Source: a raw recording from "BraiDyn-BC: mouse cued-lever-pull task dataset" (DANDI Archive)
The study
25 water-restricted, head-fixed mice trained over 15 sessions to pull a lever with the right forelimb within 1 s of a tone and hold it for a water drop, while the dorsal cortex was imaged. Rest and anaesthetised sensory sessions were also recorded.

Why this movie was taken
One of many recordings, not chosen for its content. Awake female VG1-GC#129 (VGluT1-Cre::Ai162, 158 days), training day 3. GCaMP6s in excitatory neurons, seen through intact skull, reports population calcium, not single cells. Olfactory bulbs top, visual cortex bottom, left hemisphere left. Left panel: blue-excited fluorescence, fixed contrast. Right panel: blue minus violet dF/F against each pixel's 25th percentile, black -5.5% to white +31.0%; some blood-flow signal remains on vessels. 199 frames, 0-59.4 s, about 0.3 s each (9 raw frames averaged), so faster changes are blurred. No scale. Tones (0.2 s): 3.8, 24.9, 44.3 s (successful pulls), 19.6 s (missed). Water: 4.2, 25.2, 44.8 s. Longest lever pulls: 4.1-9.2, 25.5-29.2, 44.7-46.8 s; many short pulls between, most with licking. Animal, lever and spout are not shown.

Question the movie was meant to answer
How, if at all, does activity across the dorsal cortex relate to tones, pulls, licking, water and movement early in training?

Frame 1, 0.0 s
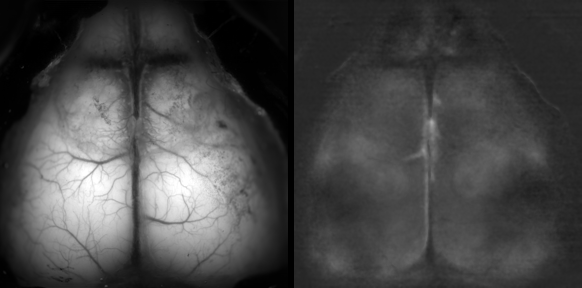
The dorsal cortex of an awake mouse is seen through its skull, from frontal motor areas behind the olfactory bulbs, through limb and face somatosensory cortex, to retrosplenial cortex along the midline and visual cortex at the back. VGluT1-expressing excitatory neurons carry GCaMP6s. When they fire, calcium enters and the indicator brightens, so each patch sums many cell bodies, dendrites and axons, weighted toward superficial layers, and decays more slowly than the spiking. Callosal connections and shared thalamic and arousal inputs usually make the hemispheres covary. The recording asks how tone, right-forelimb pull, licking and water engage these areas on training day 3, when the association is probably still weak.

Now, nearly 4 s before the first tone, the cortex is modestly raised as the mouse makes a brief uncued lever pull and lick, recorded at 0.0-0.1 s. Excitatory populations in probable limb and face sensorimotor cortex are the most active on both sides, about 7% above baseline, with frontal and visual cortex at 4-5% and lateral cortex behind the face area, probably barrel cortex, near baseline. The pull and lick could drive the limb and face activity, but one frame cannot separate this from ongoing fluctuation. The bright sagittal sinus and its tributary vein are best read as residual blood or movement signal, not neuronal firing.

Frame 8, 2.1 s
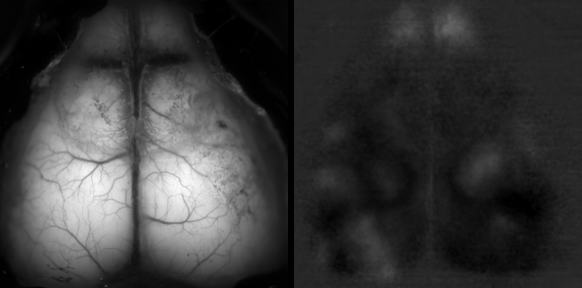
In the two seconds after the brief uncued pull and lick, the cortex slides from its broad, mildly raised state into a quieter one, while the olfactory bulbs activate on their own. Both bulbs rise from about 0.3 s, peak near 1.2 s at 10-13% above baseline and have partly decayed now. Their VGluT1-expressing mitral and tufted cells probably responded to a bout of sniffing or an odour; in other awake mice sniff timing predicts much of their activity [PMC3610170], but breathing is not shown here.

Excitatory populations in probable limb somatosensory cortex, with an extension toward the face area, hold their activity until about 0.6 s while their surroundings fade, then contract. The left patch has nearly faded while the right persists, so the hemispheres no longer match. This decay fits feedback from the pull and lick dying away. Frontal and lateral cortex drop below their baselines, suggesting less local firing, and a patch of probable left visual cortex emerges from 1.5 s, with only a faint right counterpart. No tone has sounded, so these are not cue responses.

The sinus signal vanished within 0.3 s of the pull, too fast for a typical blood-flow response, so a brief movement-linked change in the vessel or in brain depth is likelier.

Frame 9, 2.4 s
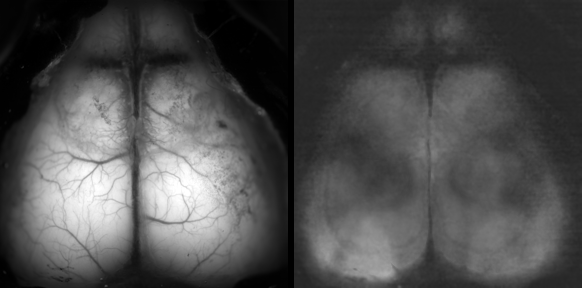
Nearly the whole dorsal cortex activates together, ending the quiet state within a single 0.3 s step and still over a second before the tone. Excitatory populations in frontal motor, midline and retrosplenial, visual and posterolateral cortex of both hemispheres swing from below baseline to clearly above it. Probable left visual cortex, already active at 2.1 s, rises highest, to about 14%. Limb and neighbouring face cortex also rise, but only by about 4-6%, and the right limb patch no longer stands out because its surroundings have caught up.

The speed suits GCaMP6s responding to synchronous firing and is too fast for ordinary blood flow. The bulbs hardly change and the skull margin brightens by only about 2%, which argues against an illumination jump.

In other awake mice, arousal or movement onset can drive widespread activation through thalamic and neuromodulatory inputs. Here no pull or lick was recorded between 0.1 and 4.1 s, and body movement in this 2 s is below the session average, so a spontaneous, internally generated event is likelier than a movement response, although small whisker or eye movements are not recorded.

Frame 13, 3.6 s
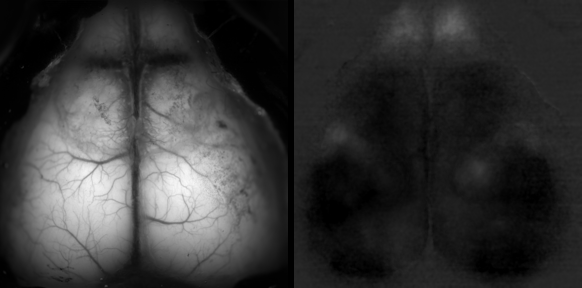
The near-global activation ends as abruptly as it began. Most cortical populations stay above baseline at 2.7 s, fall to or below it by 3.0 s, then sink further, deepest in probable barrel and posterior visual cortex. Widespread excitatory drive has probably been withdrawn. The visual signal roughly halves in each 0.3 s step, somewhat faster than the 0.36-0.65 s half-decay reported for GCaMP6s cells in other transgenic mice [PMC4177405], so blood absorption may steepen the fall. The blue-excited signal alone shows the same rise and fall, so the violet subtraction did not create the event, and the brain hardly moved.

What remains is local. Small bilateral patches in probable face or orofacial sensorimotor cortex stand out from 3.0 s; the left persists while the right weakens. Right limb somatosensory cortex re-emerges from 3.3 s without an equal left partner. No lick or pull was recorded, so smaller facial or postural movements, or ongoing activity, are likelier sources.

The olfactory bulbs stay about 4% above baseline while cortex quiets, consistent with separately driven mitral and tufted cells. These changes began before the 3.8 s tone, so they set its starting state rather than answer it.

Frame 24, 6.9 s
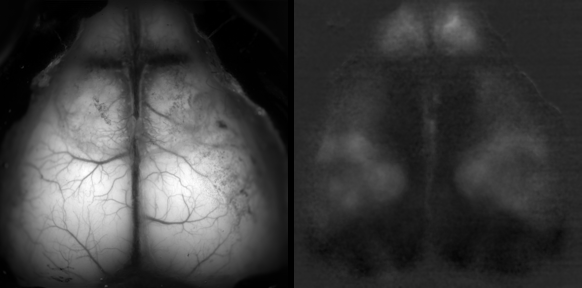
The cortex passes through two activity states around the first rewarded pull. By 4.2 s, excitatory populations in probable visual cortex and in frontolateral and face sensorimotor cortex have risen on both sides, while limb and barrel cortex remain low. Tone, pull onset, first lick and water fall within 0.4 s, so this frame cannot separate sound, movement, reward and arousal. Visual cortex also led at 2.4 s with no tone, so its early rise need not be a sound response.

Activity then shifts: both limb areas climb from about 3.9 s and by 5.1-5.4 s join the face areas in bands. These spread toward barrel cortex and persist at 6.9 s, while visual and medial frontal cortex fall below baseline. Body movement doubles from before the tone (0.7 to 1.5, then 1.9 times the session average), and licking runs from 4.1 to 6.8 s, so limb and orofacial feedback could sustain the bands. The right limb area reads higher at first because it entered the trial higher; both sides gain about 8% by 4.8 s, so neither hemisphere dominates the pull onset, and a simple contralateral forelimb signal is not enough.

The bulbs dip once at 4.8 s and then climb, perhaps through altered sniffing. The sinus brightens with pull onset, so motion or blood effects may contribute.

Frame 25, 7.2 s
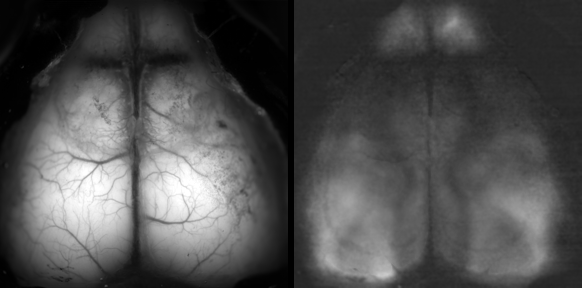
Midway through the held pull, posterior cortex switches within one 0.3 s step from below baseline to the most active part of the map. Excitatory populations in visual and posterolateral cortex of both hemispheres rise strongly, from about -2% to 14% on the left and 9% on the right, extending into probable barrel cortex. Retrosplenial and, less, medial frontal cortex also climb. The limb and face patches gain only 2-4% and lose their prominence because their neighbours have overtaken them.

The increase is uneven: a less active core on each side is bordered by stronger lateral and posterior activity, perhaps higher visual areas surrounding primary visual cortex, though no area map is given.

No tone or water delivery coincides, since both came about 3 s earlier. The last recorded lick was at 6.8 s while the lever stays pulled, so the surge follows the end of a licking bout; a pause in orofacial movement or a shift of arousal could release it. As at 2.4 s, posterior cortex gains more than limb cortex, so a recurring internal or arousal-related event is more likely than a delayed reward response. The nearly unchanged bulbs argue against a uniform illumination jump.

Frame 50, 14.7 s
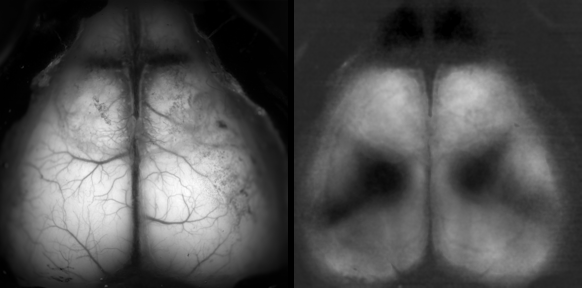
The cortex swings from a somatosensory-dominated state into its opposite, with no tone or water to prompt it. By 8.4 s the posterior surge has faded, and excitatory populations in limb and barrel cortex again lead on both sides, with strong bulbs and low frontal cortex, as body movement reaches its highest value of the minute. This persists just after the pull ends at 9.2 s, weakens by 10.8 s and returns by 12.0 s with two short pulls and licking at 11.2-12.1 s, so renewed movement can explain the return. Left far-posterior visual cortex stays more active than the right from about 9.9 s.

At 13.2 s visual and barrel cortex on both sides surge in one step, to 17-19% and 12-14%, and fade over about 0.6 s. Limb cortex and the bulbs then sink, and from 14.1 s frontal motor cortex climbs steeply. At 14.7 s it is strongly active at about 17%, with retrosplenial, lateral face and visual cortex raised, while a limb-to-barrel band and the bulbs lie below baseline. Body movement has fallen from 2.3 to 0.5-0.9 times average, so reduced sensory drive is supported; the frontal climb may be internally generated or may prepare a pull.

Opposite changes in neighbouring areas argue against an illumination jump. The bulbs rise and fall here with limb cortex, so although they stayed raised as cortex quieted at 3.6 s, the two may share a behavioural state.

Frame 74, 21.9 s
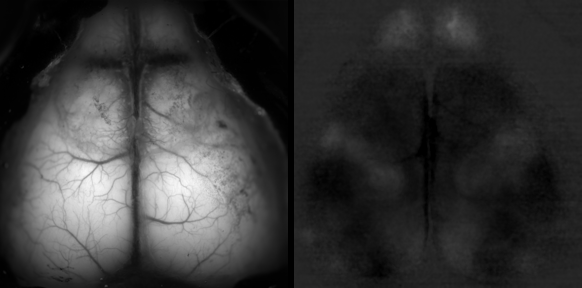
The cortex fires a series of brief, widespread bursts on top of a frontal-and-posterior state, and the missed tone adds no clear change to it. Frontal motor cortex is at its peak of about 18% as an uncued pull and licks begin at 15.1 s. By 15.9 s frontal activity has dropped to a third while limb, face, barrel and visual cortex are raised, so frontal activation leads this movement and fades during it.

By 17.1 s most areas are near or below baseline. At 17.4 s and again at 18.6 s visual cortex leaps within one 0.3 s step to about 20-25%, with retrosplenial, barrel and frontal cortex, and each burst mostly decays within about 0.6 s. Frontal cortex stays raised at 8-13% through 19.5 s while the bulbs sink to the display floor. The tone at 19.6 s falls into this state, and visual and frontal activity in the next frame stays within the range of the preceding bursts. At 20.7 s visual cortex surges again, with an uncued pull and licks and a bright sinus. Activity then collapses by 21.9 s to a faint limb-to-face band with raised bulbs above a suppressed cortex.

The untoned bursts make a purely tone-evoked response unlikely. Entering the tone with low sensorimotor drive and little movement (0.6 times average) may have favoured the miss, though one trial cannot show this. The sinus darkens at the end, so blood signal probably exaggerates the final drop.

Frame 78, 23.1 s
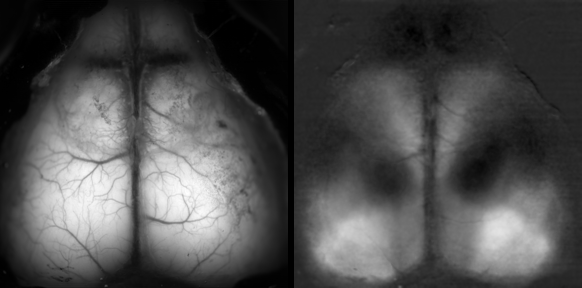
The cortex enters another posterior burst, again with no tone or water near and with no pull or lick. The limb-to-face band disappears by 22.2 s, and by 22.5 s limb cortex on both sides lies about 4% below baseline while medial frontal populations begin to edge up. The bulbs fall more gradually and are below baseline by 22.8 s. Body movement in this 2 s is the lowest of the recording so far, 0.2 times the session average, which supports stillness as the state that bulbs and limb cortex share.

Within the next 0.3 s step, probable visual cortex jumps from just below baseline to about 20% in both hemispheres, with smaller rises in frontal, retrosplenial and barrel cortex. Limb cortex gains about 5% yet only regains baseline, so it is the least engaged part of this event. With the mouse so still, an internally generated event fits better than movement-driven arousal; an eye movement is not excluded. Unlike at 7.2 s, the visual core leads rather than its surround. Fine outlines at the skull edge mark a very small displacement, which would not produce such area-shaped differences. The recurrence further weakens a tone-evoked reading of the visual rise at 20.7 s.

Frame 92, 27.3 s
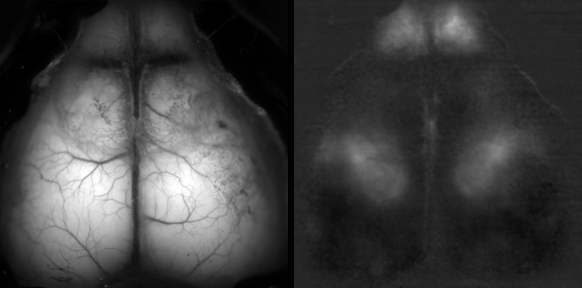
The cortex switches from its frontal-and-visual state into a somatosensory one around the second rewarded pull. First, limb-to-face cortex sinks further by 23.7 s as visual activity fades. Visual cortex bursts again at 24.0 s, halves, and bursts once more at 24.6 s. In that last frame before the tone, excitatory populations across posterior and frontal cortex are strongly active, so the tone cannot have caused that rise.

The activity is already falling in the frame that contains the tone, a first lick and a very short pull, and by 25.2 s, after tone and water, it has collapsed and the bulbs have recovered. Faint limb and face patches appear at 25.8 s, just after the long pull begins, then strengthen into nearly symmetric bands through 27.3 s with bright bulbs and suppressed posterior cortex. Licking is continuous from 25.0 s and body movement rises well above average, so feedback from holding, licking and probable sniffing fits this slower build-up. It resembles the first held pull, and again neither limb area clearly leads, so whole-body or orofacial drive fits better than a contralateral forelimb signal alone. Vessel brightening at 25.2 s means motion or blood signal may exaggerate the switch.

Because this success also began from low limb and bulb activity, my 21.9 s suggestion that such a state favoured the miss is weakened.

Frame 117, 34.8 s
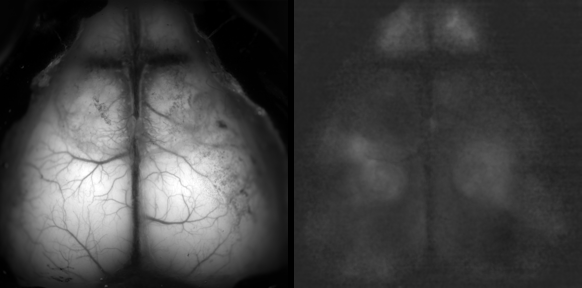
With no tone or water to prompt it, the cortex moves from the held-pull somatosensory state back to the frontal-and-posterior one. The limb-to-face bands persist through 28.5 s and past the long pull's end at 29.2 s, and are strongest near 30.0 s. Short pulls at 29.5-30.2, 30.6 and 31.1-31.8 s, licking until 30.2 s and high body movement continue through this time, so ongoing movement can account for their persistence. Excitatory activity then spreads laterally, filling barrel cortex on both sides by 31.2 s, perhaps through whisking. Far-posterior visual cortex also emerges, much more strongly on the left by 32.4 s, as the bulbs weaken.

Movement drops in 32-34 s to 0.6 times average. At 33.6 s visual, barrel, retrosplenial and medial frontal cortex are raised around a low limb core, and the bulbs are near baseline. Active barrel cortex beside quieter limb cortex means these areas need not switch together, refining my 14.7 s grouping; the bulbs follow limb cortex more closely.

A short pull and licks begin at 34.0 s. By 34.8 s the wider activity has collapsed, leaving weak limb patches, a left face patch and recovering bulbs, which this renewed movement and probable sniffing could explain. The sinus brightens at 29.7 s and more at 34.2 s, both with a pull, and warns of motion or blood signal.

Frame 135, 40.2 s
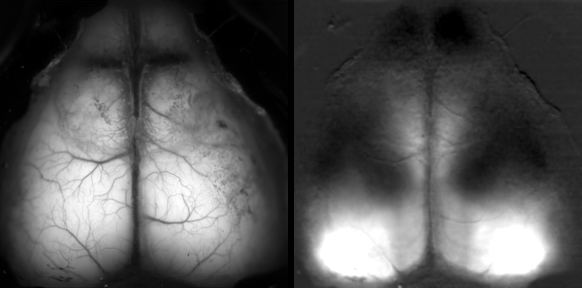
The cortex passes from near-silence outside the olfactory bulbs to its strongest visual activation so far, with no tone or water nearby. By 35.4-35.7 s the bulbs peak while most cortex, including both limb areas, falls below baseline, leaving a right patch in probable barrel cortex. Bulbs and limb cortex therefore can separate, weakening my 34.8 s statement that they track each other.

Retrosplenial populations emerge bilaterally by 36.6 s and strengthen at 36.9 s, when a single brief pull and lick occur and the sinus flashes. The mouse then becomes still, at 0.4 times average movement. Visual cortex rises by 38.4 s, bursts to about 20% on both sides at 38.7 s with frontal and barrel cortex, and is back near baseline by 39.3 s, when the limb cores and bulbs, especially the right, have dropped. It climbs again from 39.6 s, and by 40.2 s both visual areas reach the display ceiling, with medial frontal and retrosplenial cortex also active, while the limb-to-face band stays near baseline and both bulbs are low.

Stillness with an internally driven visual state, or an eye movement, could explain this. Skull-edge outlines mark the largest displacement of the minute, but it is tiny and would not create this area-specific, bilateral pattern.

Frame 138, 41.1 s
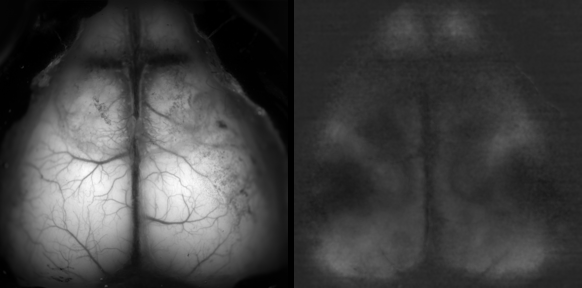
The cortex leaves its visually dominated state as the mouse makes a brief uncued pull and licks (40.4-40.9 s), and starts back toward an orofacial one. Visual populations decline first: by 40.5 s they have dropped from the display ceiling, while medial frontal and retrosplenial populations remain nearly as active as before. All three then fade together through 40.8 s, leaving visual cortex only slightly raised at 41.1 s. The staggered decline suggests that drive to visual cortex is withdrawn before midline activity ends. Visual signal loses about a third to a half in each 0.3 s step, near the fast end for GCaMP6s, and vessels near the midline brighten at 40.5 s with the pull, so motion or blood signal may steepen the fall.

As the midline fades, the bulbs climb above baseline by 40.8-41.1 s, when probable face patches stand out on both sides. The recorded licking, with probable sniffing, could drive both. Barrel cortex stays low and the limb areas barely rise above baseline, so the bulbs return with face cortex here rather than with limb cortex, further loosening the link proposed at 34.8 s.

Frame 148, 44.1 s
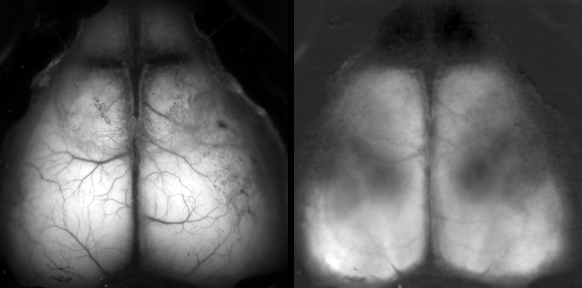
The cortex abandons its brief orofacial turn and fires three broad frontal-and-posterior bursts before the third tone. By 41.7 s most populations have dropped below baseline while the bulbs are strong, leaving a left visual patch and a trace of face activity, so the orofacial state I expected at 41.1 s did not develop. Midline cortex, probably cingulate and retrosplenial, emerges first at 42.0 s. By 42.6 s medial frontal and visual cortex are also strongly raised, and the bulbs have faded to near baseline.

This burst collapses by 42.9 s, when visual cortex is near baseline and face cortex below it. A second builds through 43.2-43.5 s and collapses at 43.8 s, and the third at 44.1 s is the largest, reaching about 22-24% in visual and 15% in medial frontal cortex. Barrel, lateral frontal and limb cortex join within the same step, limb cortex from about -2% to 8-10%, so they share the burst although they remain its least active parts. The bulbs fall below baseline. Body movement is low, 0.3 times average at 42-44 s, and no pull or lick occurs, so reduced limb feedback and an internally generated rhythm fit; pull preparation is possible.

The bursts begin almost 2 s before the 44.3 s tone, so the tone cannot have started them. A similar state preceded the 24.9 s success, and a related one the miss, so it does not predict outcome here.

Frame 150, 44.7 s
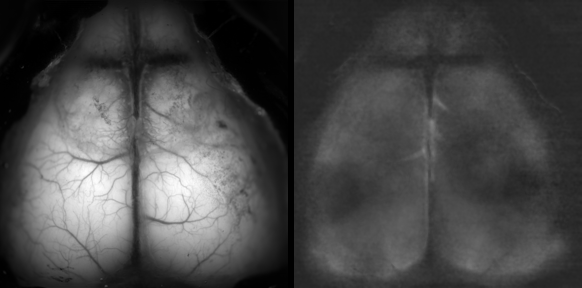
The cortex lets go of its frontal-and-posterior state just as the third trial begins. Excitatory populations in medial frontal, retrosplenial and visual cortex have fallen sharply by 44.4 s, just after the tone and with the first lick, and fall again by 44.7 s, as the long pull starts, to slightly above baseline. The bulbs climb from below baseline to above it at the same time, probably through renewed sniffing. The limb cores also weaken, and they lose their outline because surrounding activity has fallen further; the lowest populations now lie more laterally, in probable barrel cortex, with modest bilateral activity left in front of them in frontolateral and face cortex. The recorded licking or leftover activity could explain this.

A similar collapse followed the second successful tone, and others followed uncued pulls and licks at 15.1 and 20.7 s, so the start of movement may help end this state; but the earlier collapses at 3.0, 42.9 and 43.8 s came with no tone, pull or lick, so none of these is required. Simultaneous brightness of the sinus and its branches suggests that motion or blood signal steepens the fall. No clear left forelimb response has appeared yet.

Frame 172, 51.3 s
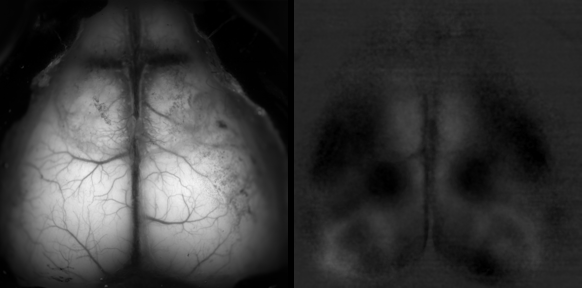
The third rewarded pull engages the same somatosensory state as the first two, then the cortex swings into bursts again. By 45.9 s excitatory populations form limb-to-face bands in both hemispheres, and these strengthen to 47.1 s, just past the pull's end, with bright bulbs. Their recurrence makes this the most consistent pull-period pattern here. The left limb and face areas are about 2-3% stronger for the first second, contralateral to the pulling limb, but the sides nearly match by 46.8 s; neither earlier pull showed a comparable limb lead, so licking, posture and probable sniffing remain likely contributors.

By 48.0 s the bands have shrunk to limb cores, while left barrel and posterolateral visual cortex rise. A bilateral visual, retrosplenial and frontal burst at 48.6-48.9 s immediately precedes a short pull and lick at 49.1 s, and is fading at 49.2 s.

By 50.1 s most of the cortex drops to the display floor, its deepest fall so far, sparing the bulbs and partly visual cortex. Withdrawn excitatory drive could contribute, but blood volume may exaggerate it. At 50.4 s visual, retrosplenial and medial frontal cortex burst from this floor in one step, visual cortex reaching 13-17%, while the mouse is still (0.2 times average). By 51.3 s that burst has nearly decayed: medial frontal cortex and a ring around the visual core are its last trace, and limb cores and lateral face cortex are low again, with the bulbs near baseline.

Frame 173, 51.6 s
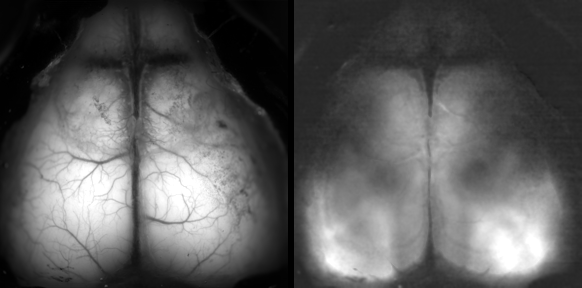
Visual cortex switches on within one 0.3 s step in a new widespread burst, 1.2 s after the last one and with no tone or water near; an uncued short pull and licks begin at 51.6-51.7 s, within this frame. On the right, excitatory populations reach the display ceiling across what is probably primary visual cortex, whose core was quieter than its surround a moment earlier. On the left, the strongest activity follows the lateral and posterior border around a less active core, so the hemispheres recruit different parts of the visual network. Medial frontal and retrosplenial cortex rise together to about 15%.

Limb cortex gains as much as frontal cortex, from about -4% to 10%, yet its cores remain relative lows, and lateral face cortex rises less; the bulbs stay near baseline. The burst resembles those at 18.6 and 44.1 s, which came with no pull, so movement is not required for it, although an internally generated burst and the onset of a pull may be linked. An eye movement might add to the visual asymmetry. Sharp vessel outlines suggest slight motion or blood signal, but would not readily produce such area-shaped differences.

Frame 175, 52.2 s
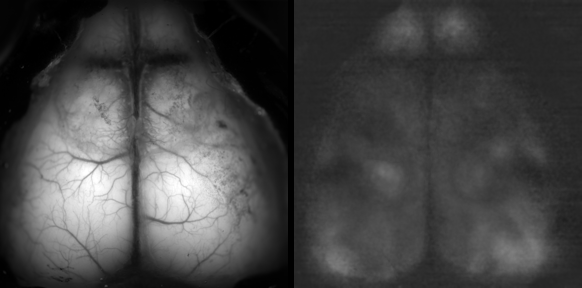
The frontal-and-posterior burst collapses within 0.6 s during a short uncued pull and licking (51.6-52.2 s), and the cortex turns toward a sniffing-and-limb pattern without a tone or water. Excitatory populations in visual cortex drop from the display ceiling by 51.9 s, while medial frontal and retrosplenial populations stay moderately raised. By 52.2 s those midline areas are only slightly above baseline, and weak lateral visual activity remains on both sides. As at 40.5 s, this fall is near the fast limit for GCaMP6s, so motion or blood signal may steepen it.

The bulbs begin rising by 51.9 s and are clearly active at 52.2 s, probably through renewed sniffing. Limb cortex is not newly recruited: its signal declines on both sides from its 51.6 s peak, but more slowly than its surroundings, and slowest in the left core, which therefore stands out about 2% above the right. Small right-sided patches, probably face cortex, hold, while probable barrel cortex falls. The left limb excess is contralateral to the pulling limb, so the recorded right-forelimb pull may sustain it, though hindlimb or postural feedback could too.

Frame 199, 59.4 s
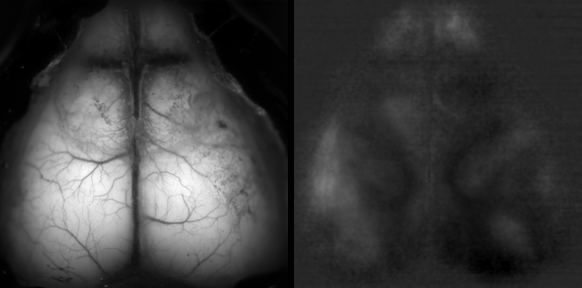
The cortex ends in a lopsided lateral state after two more frontal-and-posterior bursts, with no tone or water. The left limb excess seen at 52.2 s does not develop into a held-pull pattern: by 53.4 s limb populations on both sides fall to the display floor while the bulbs, especially the right, stay active. A burst at 53.7 s lifts visual cortex to 17-19%, with retrosplenial and frontal cortex. As it decays, retrosplenial cortex outlasts the rest and the bulbs drop below baseline by 54.6 s. A second burst at 54.9-55.2 s immediately precedes a short pull and lick at 55.4 s, and most activity is gone by 56.4 s. Movement is minimal, 0.2 times average, in 54-56 s.

At 57.0 s the bulbs have recovered while limb cortex stays low, so sniffing and limb drive can clearly separate. Lateral face and barrel cortex are bilaterally active by 57.9 s, as a final short pull and licking begin, and limb cortex joins by 58.2 s, peaking near 58.5 s; bright vessels suggest motion or blood signal adds to it. By 59.4 s the left side persists, while the right keeps only a faint limb-to-face band and a visual patch.

Across this minute, bilateral limb-to-face activity recurs with all three rewarded pulls and follows body movement, but similar shifts occur without tone or water, so no separate tone response is demonstrated.

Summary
VGluT1-expressing excitatory neurons admit calcium when they fire, so GCaMP6s reports summed population activity across the cortex and olfactory bulbs. Over the minute, the cortex moved between two broad patterns. While the mouse moved, limb-to-face somatosensory bands rose on both sides, usually with active bulbs and quiet posterior cortex (5.4-6.9, 8.4, 25.8-30.3 and 45.9-47.1 s). While it was stiller, visual, retrosplenial and medial frontal areas rose, with limb cortex relatively low, mostly as brief bursts that switched on in one or two 0.3 s steps and largely decayed within about 0.6 s. About two dozen peaks occurred, often 0.6-1.5 s apart (17.4, 18.6; 23.1, 24.0, 24.6; 42.6, 43.5, 44.1; 50.4, 51.6 s). The largest reached about 30% in visual cortex (40.2 s). The same bursts appear before blood-flow correction, and the brain moved too little to create them; blood signal may still steepen their falls. Mixed states also occurred, such as the posterolateral surge during a held pull (7.2 s) and the left-dominated activity at 59.4 s.

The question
The movie answers partly. The clearest relation is with movement: in 2 s bins, limb cortex and bulbs followed body movement (correlations about 0.7-0.8), while frontal, retrosplenial and visual cortex ran opposite (about -0.5 to -0.6). Limb-to-face activity accompanied all three long rewarded pulls, was interrupted in the first (7.2 s), and continued after the second while short pulls, licking and movement went on. Movement-related feedback is therefore better supported than holding itself. A left-hemisphere limb lead, expected for the right forelimb, appeared only early in the third pull. Limb cortex also followed movement in this mouse at rest and in two other mice in the task. Frontal and visual cortex did not run opposite to movement there, so that part may be specific to this clip. A frontal-and-posterior peak fell within about 0.6 s before, or at, the start of 9 of 13 lick or pull bouts, more than the roughly 4 expected by chance, and faded as the bout went on. In the other two task mice frontal activity rose mainly at bout onset, so this lead may not be general. No separate tone or water response is demonstrated: these events fall within 0.4 s of each other and near pull and lick onset, and bursts also occurred without them. Licking and pulling nearly always coincided, and four tones cannot show learning.

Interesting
First, the bursts were about three times more frequent in 2 s periods of average or less movement, and often ended in a pull. They could be a slow rhythm of quiet wakefulness whose peaks favour movement onset; in other mice, self-initiated pulls favour particular phases of slow cortical activity [PMC9671502]. Brief, large events resembling interictal spikes occur in some other GCaMP6 mouse lines [PMC5604087], but they are often strongest anterolaterally, whereas these are posterior and vary in shape. I am fairly sure of the pattern, unsure of the cause; local field potentials with body and pupil video over whole sessions would test it.

Second, the olfactory bulbs were strong with limb-to-face bands at 27.3 s, but active without limb cortex at 35.7 and 57.0 s. Sniffing may join movement bouts without being tied to them. I am moderately sure that the two can separate; sniffing itself is a guess. Recording respiration, and blocking the nostrils, would test it.

Third, visual networks were recruited differently: the surround led at 7.2 s, the core at 23.1 s, and the two hemispheres differed at 51.6 s. Eye movements or different internal inputs could explain this. A light-evoked map from this mouse under anaesthesia supports the visual identity but does not separate its areas, so confidence is low to moderate; retinotopic mapping, eye tracking and recordings in darkness would help.

